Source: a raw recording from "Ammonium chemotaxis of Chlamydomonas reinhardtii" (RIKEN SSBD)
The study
Petri dish assays of how swimming green algae respond to ammonium, using wild-type strains, motility, phototaxis and ammonium-transport mutants, and AGG1 transgenic lines. Cells in ammonium-free liquid about 2 mm deep (10^6 cells/ml, even white light) lie between two 20 mm agarose blocks, one with 21 mM NH4Cl and one with none; a gradient forms by diffusion.

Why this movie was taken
It is one of three similar recordings of CC-124 (agg1-) transgenic lines expressing AGG1-3xHA. Colour photos from above show four 100 mm dishes: line #6 in the top row, #13 in the bottom (inferred from tag positions, uncertain). Each has a block at left and right; which holds ammonium is not marked, and any difference between columns is unrecorded. Green is the algae's own pigment and reflects local cell density, through movement or growth; single cells are not resolved. Nine frames on a 3 h grid: frames 1, 2, 3, 5 and 9 are photos at 0.0 (setup, blocks added), 2.9, 4.9, 11.6 and 23.7 h; the others are black. About 240 µm/pixel (estimated). Dishes were cropped, centred, rescaled and tiled, so small shifts remain; exposure, tint and glare vary.

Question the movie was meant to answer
Does the distribution of cells in each dish change relative to the two blocks over about a day, and do the two lines or the individual dishes differ?

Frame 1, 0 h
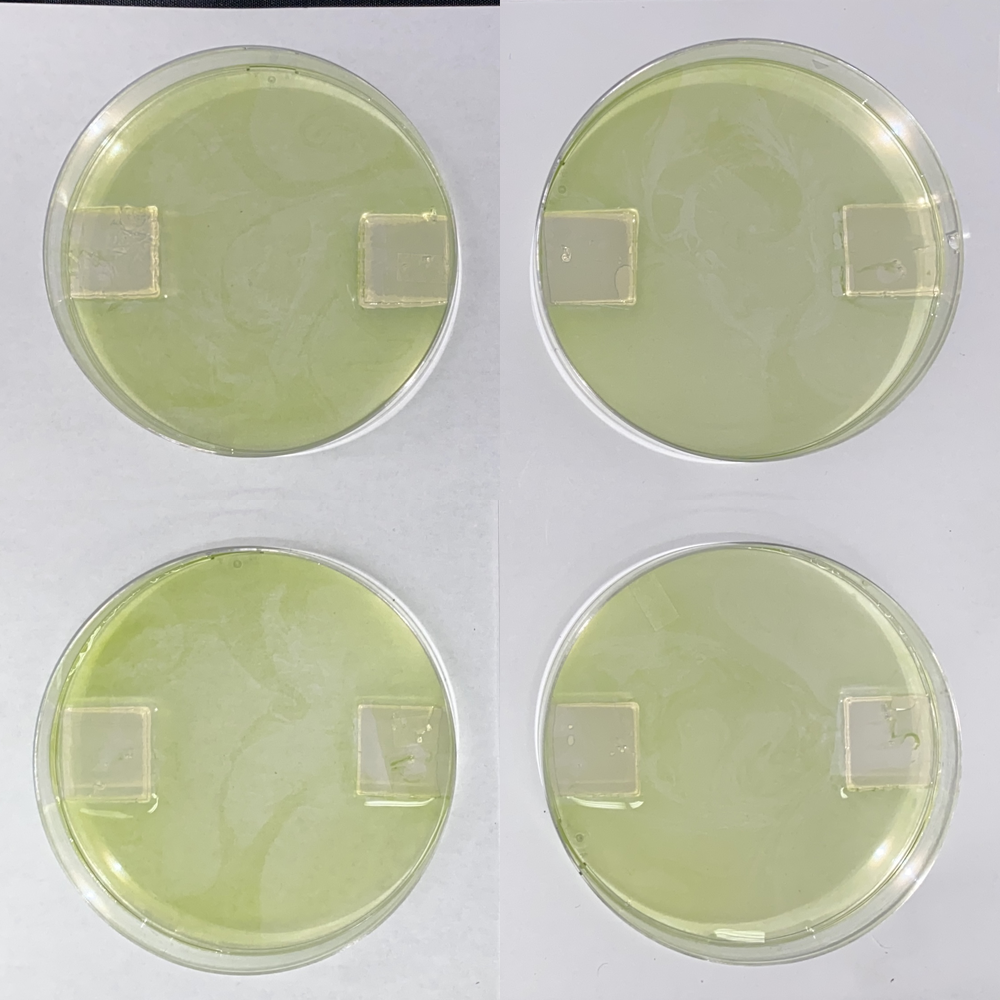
Each dish holds a population of *Chlamydomonas reinhardtii*, a single-celled alga that swims with two beating flagella and whose chlorophyll makes cell density visible. Ammonium is its readily assimilated nitrogen source, and CC-124 typically also carries nit mutations that prevent nitrate use (PMC8309459), so finding ammonium matters. Cells could accumulate near it by steering, changing swimming speed or settling, and later by dividing. CC-124 also carries agg1; in other work this mutation underlies its negative phototaxis, and AGG1 is a mitochondrial protein. Lines #6 and #13 add back AGG1-3xHA, so the assay asks how such cells distribute in an ammonium gradient.

At setup, that gradient has barely begun: ammonium should diffuse only several millimetres in the first few hours, against nearly 5 cm between blocks. Accordingly, the cells fill the liquid throughout all four dishes, with no consistent accumulation at either block. The agarose displaces most of the suspension, but some has slipped beneath blocks as a thin film: under the right block of left-column #13 it forms a sharp-edged wedge beside a clear, probably air-filled patch. Faint swirls of denser and sparser suspension are probably left by pouring and block placement, although swimming-driven patterning could contribute. The lower left dish looks greener toward its rim, but the cause is unclear and uneven lighting may contribute. This is the mixed baseline for later redistribution.

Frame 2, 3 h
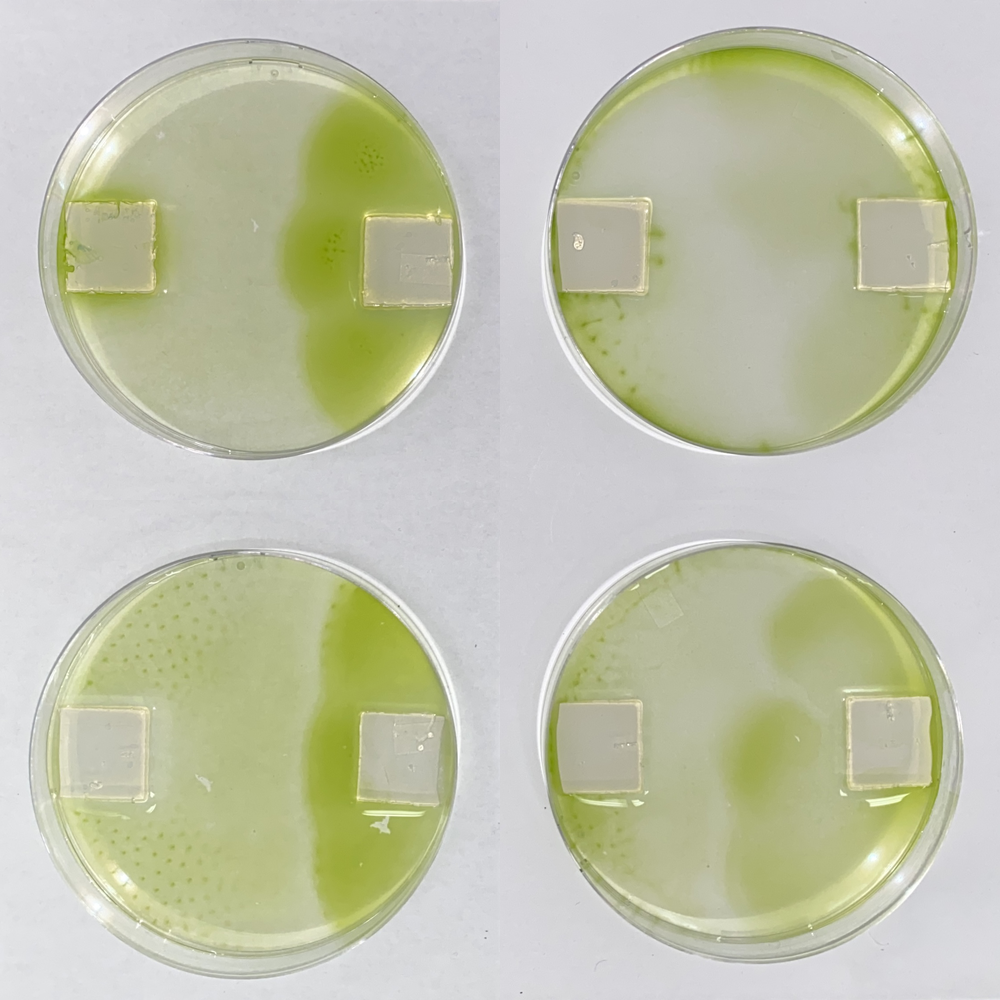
The cells have left their mixed starting state and moved toward the half-dish at the right-hand block. In both left-column dishes they pack into a dense, sharp-edged band while the liquid elsewhere thins, strongly in line #6. Three hours is too short for growth to explain this, but ample for swimming centimetres. Ammonium attraction fits if that block holds it: the band reaches a centimetre or two out from the block, where trace ammonium could already have arrived ahead of the main front. However, the scalloped band spans nearly the whole dish rather than ringing the block, so light-directed swimming or liquid flow may contribute.

The right-column cells shift far less toward the right and arrange differently: #6 gathers largely along the rim, whereas #13 forms diffuse patches partly separate from the block. A narrow halo surrounds the left block in the first #6 dish, so cells can also collect briefly away from the right-hand block. Regular dots about 3 mm apart, clearest in the first #13 dish on the side away from the band, are probably bioconvection plumes, formed as upswimming cells collect and sink together. Sister dishes differ too much to assign a line effect.

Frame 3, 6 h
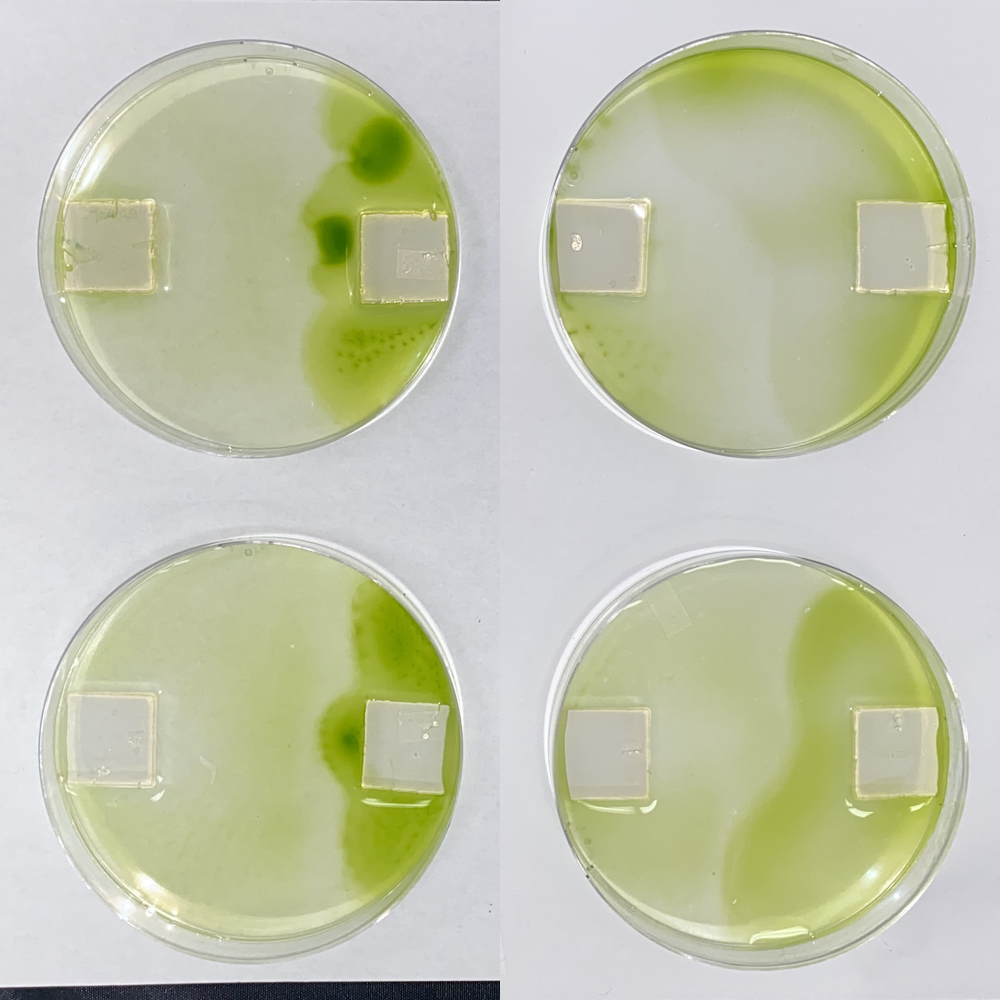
By about 4.9 h, the cells in the left-column dishes have packed closer to the right-hand block. In #6, the broad band has broken into two compact, very dense foci, one facing the block and one beside it, plus a looser lobe dotted with plumes. In #13, it has drawn back into three lobes, the densest spot against the block's inner face. Two hours is too short for growth to explain this, so cells are relocating. Ammonium should by now reach roughly a centimetre, which could draw cells to the facing foci, but the off-axis lobes suggest that convection or light responses also shape the pattern.

The halo at the first #6 dish's left block has largely dispersed, so it was transient. Right-column #13 patches have merged into a sinuous band, still mostly separate from the block, while #6 remains mainly along the rim. Plumes fade on the left of both #13 dishes, probably as cell density or upward swimming changes there. Columns still differ more than lines.

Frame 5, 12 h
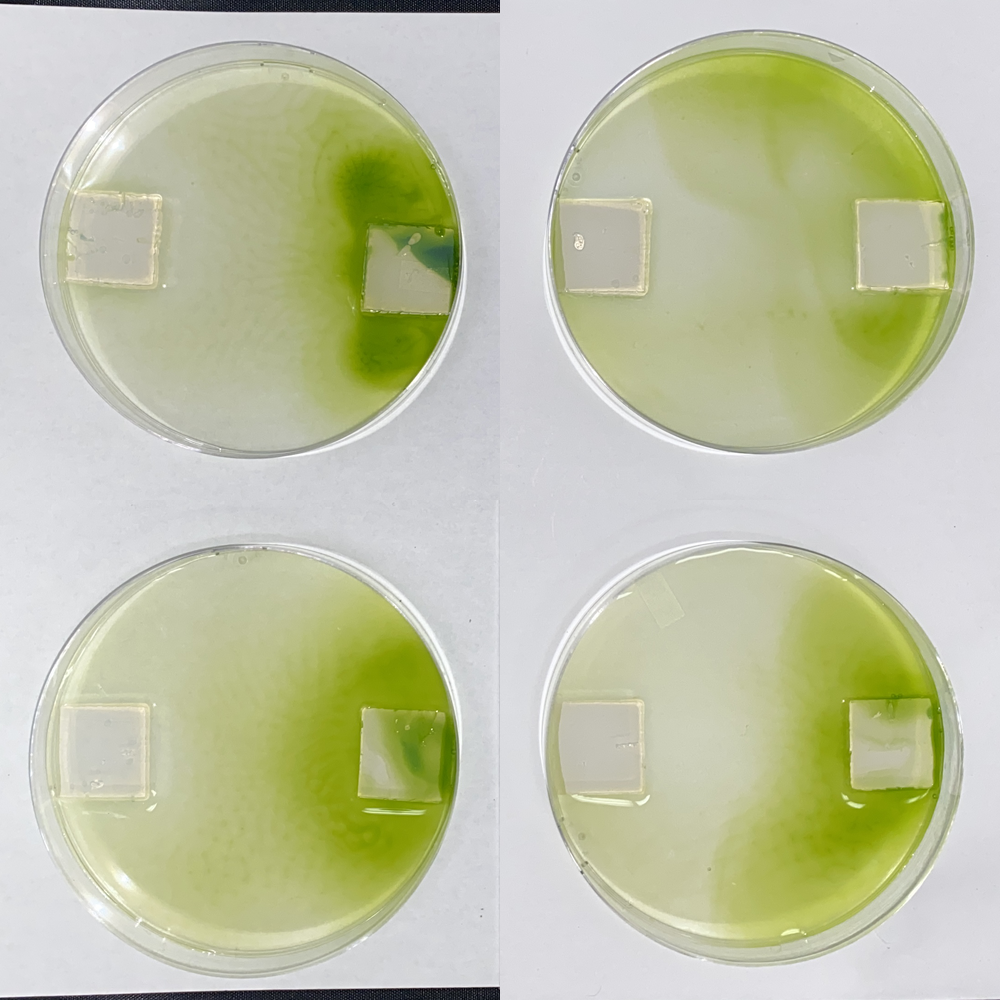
By 11.6 h, the cells of three dishes, including right-column #13, are concentrated around the right-hand block. Those #13 cells have left their separate band, so the two #13 dishes now look alike while the #6 dishes diverge; column no longer sorts the dishes cleanly. No dish gathers cells comparably at its left block, which strengthens the case that the right block holds ammonium.

In left-column #6, the compact focus facing the block has dispersed. The densest masses now lie on either side of the block, with a thinner band along its inner face. Cells also appear beneath this block and those of both #13 dishes: a sharp-edged patch in #6, more diffuse ones in #13, probably where cells swim into a liquid film under the agarose. Left-column #13 keeps a clear patch at its block's inner edge, probably trapped air. Edges elsewhere have softened as ammonium spreads roughly 1–2 cm, perhaps flattening the steepest gradient. Fine ripples in the liquid, and filaments radiating from one of the #6 masses, suggest bioconvection, which would stir ammonium too. Division may now contribute. Right-column #6 cells remain mainly in rim-linked lobes, with only a modest patch beside the block.

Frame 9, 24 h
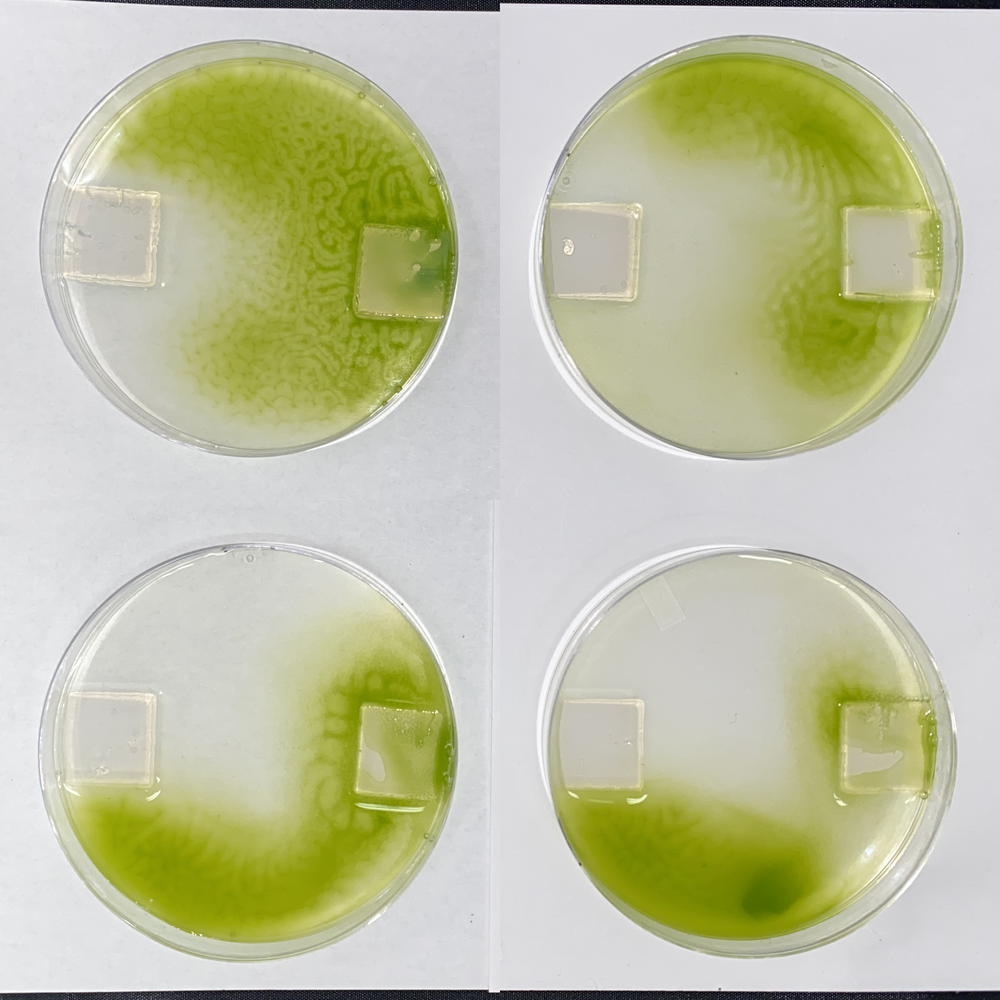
Cells are leaving the right-hand block's surroundings in three dishes, so their 12 h gathering was not an endpoint. In the first #6 dish they have spread from the dense masses over most of the liquid. In both #13 dishes most now crowd the lower rim toward the left block, including one very dense focus in the right-column dish, leaving a halo at the right block that is much reduced there. Right-column #6 does the opposite: its cells have become denser near the right block as well as along the upper rim. Ammonium spread, bioconvective stirring and uptake have probably flattened the gradient, and fed cells may respond less. Alternatively, cells still short of nitrogen may be becoming gametes, which in other work lose ammonium chemotaxis in the light (PMC4844308). Emptied areas show relocation, while the greater overall pigment in every dish suggests growth or greening too.

Maze-like ridges in the first #6 dish, and stripes in its sister, indicate vigorous bioconvection by motile cells. Beneath three right blocks the cells have spread, consistent with a liquid film; clear patches in #13 are probably air gaps. Bubbles now line several right-block edges, perhaps photosynthetic oxygen.

No left block is ringed, so the right still looks like the ammonium source. Pattern now follows row: #6 favours the upper half, though the first #6 dish also has a large lower lobe, and #13 the lower. Line, light direction or dish position could explain this, and two dishes each cannot separate them.

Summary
*Chlamydomonas* cells swim with two flagella and can redistribute over centimetres within hours, while ammonium diffuses slowly from its block. At 0 h the cells were spread through all four dishes. By 2.9 h, too soon for growth to explain it, they had formed dense right-side bands in the left-column dishes, rim-linked accumulation in right-column #6 and diffuse patches in right-column #13. By 4.9 h the left-column cells had condensed into lobes and foci beside the right block. By 11.6 h three dishes had their main mass around that block, with cells beneath it. By 23.7 h these three had partly dispersed: left-column #6 spread broadly and #13 massed along the lower rim, with a halo still at the right block, while right-column #6 grew denser along the upper rim and near its right block. Attraction to ammonium, later weakened by diffusion, stirring, uptake or a change in cell state, probably explains much of this. Light responses, bioconvection and, later, growth probably contribute; in other work phototaxis-defective strains still perform ammonium chemotaxis normally (PMC11621555), so steering by light is not required.

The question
The movie answers this partly. Cell distribution clearly changes: mixed at 0 h, biased to the right half by 2.9 h, gathered around the right block in three dishes at 11.6 h, and partly redistributed along the rims at 23.7 h. The lasting asymmetry between blocks suggests the right one holds ammonium, but that is inferred from the cells and so cannot independently prove chemotaxis. Individual dishes clearly differ; right-column #6 gathers late and weakly at the block. The early column difference recurs in both sister recordings, where left-column cells of both lines gather in the right half within 2–7 h and right-column cells gather far less, so the columns probably differ in some unrecorded treatment and may not be replicates. A line difference is not established: column sorted the dishes at 2.9–4.9 h and row at 23.7 h, with only two dishes per line. Without the agg1 parent here, AGG1's effect cannot be judged.

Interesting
1. Cells collect beneath three right blocks by 11.6 h, but beneath no left block comparably. Some suspension lay under blocks at setup and had thinned under the right ones by 2.9 h, so a liquid film exists and cells probably re-entered it, perhaps following ammonium, although block seating could differ. Moderate confidence. Swap block positions, seal the undersides and image from the side.

2. Convection changes from dots about 3 mm apart (2.9 h) to ripples (11.6 h) and a maze (23.7 h, first #6 dish). Local density, depth or swimming state may set the pattern, and the flow may erase the gradient. Bioconvection is likely, its effect on ammonium a guess. Vary density and depth, include immotile mutants, and map flow and ammonium.

3. By 23.7 h, #6 favours the upper half and #13 the lower. In the sister recordings left-column #13 again leans to the lower half at about 24–25 h, but less strongly, while left-column #6 leans up in one and down in the other. AGG1 expression might alter phototactic sign, but uneven light or dish position could do the same, since each line kept its row. Low confidence. Randomize and rotate dishes, compare darkness with uniform light, include the parent, and measure HA-tagged protein and phototaxis.

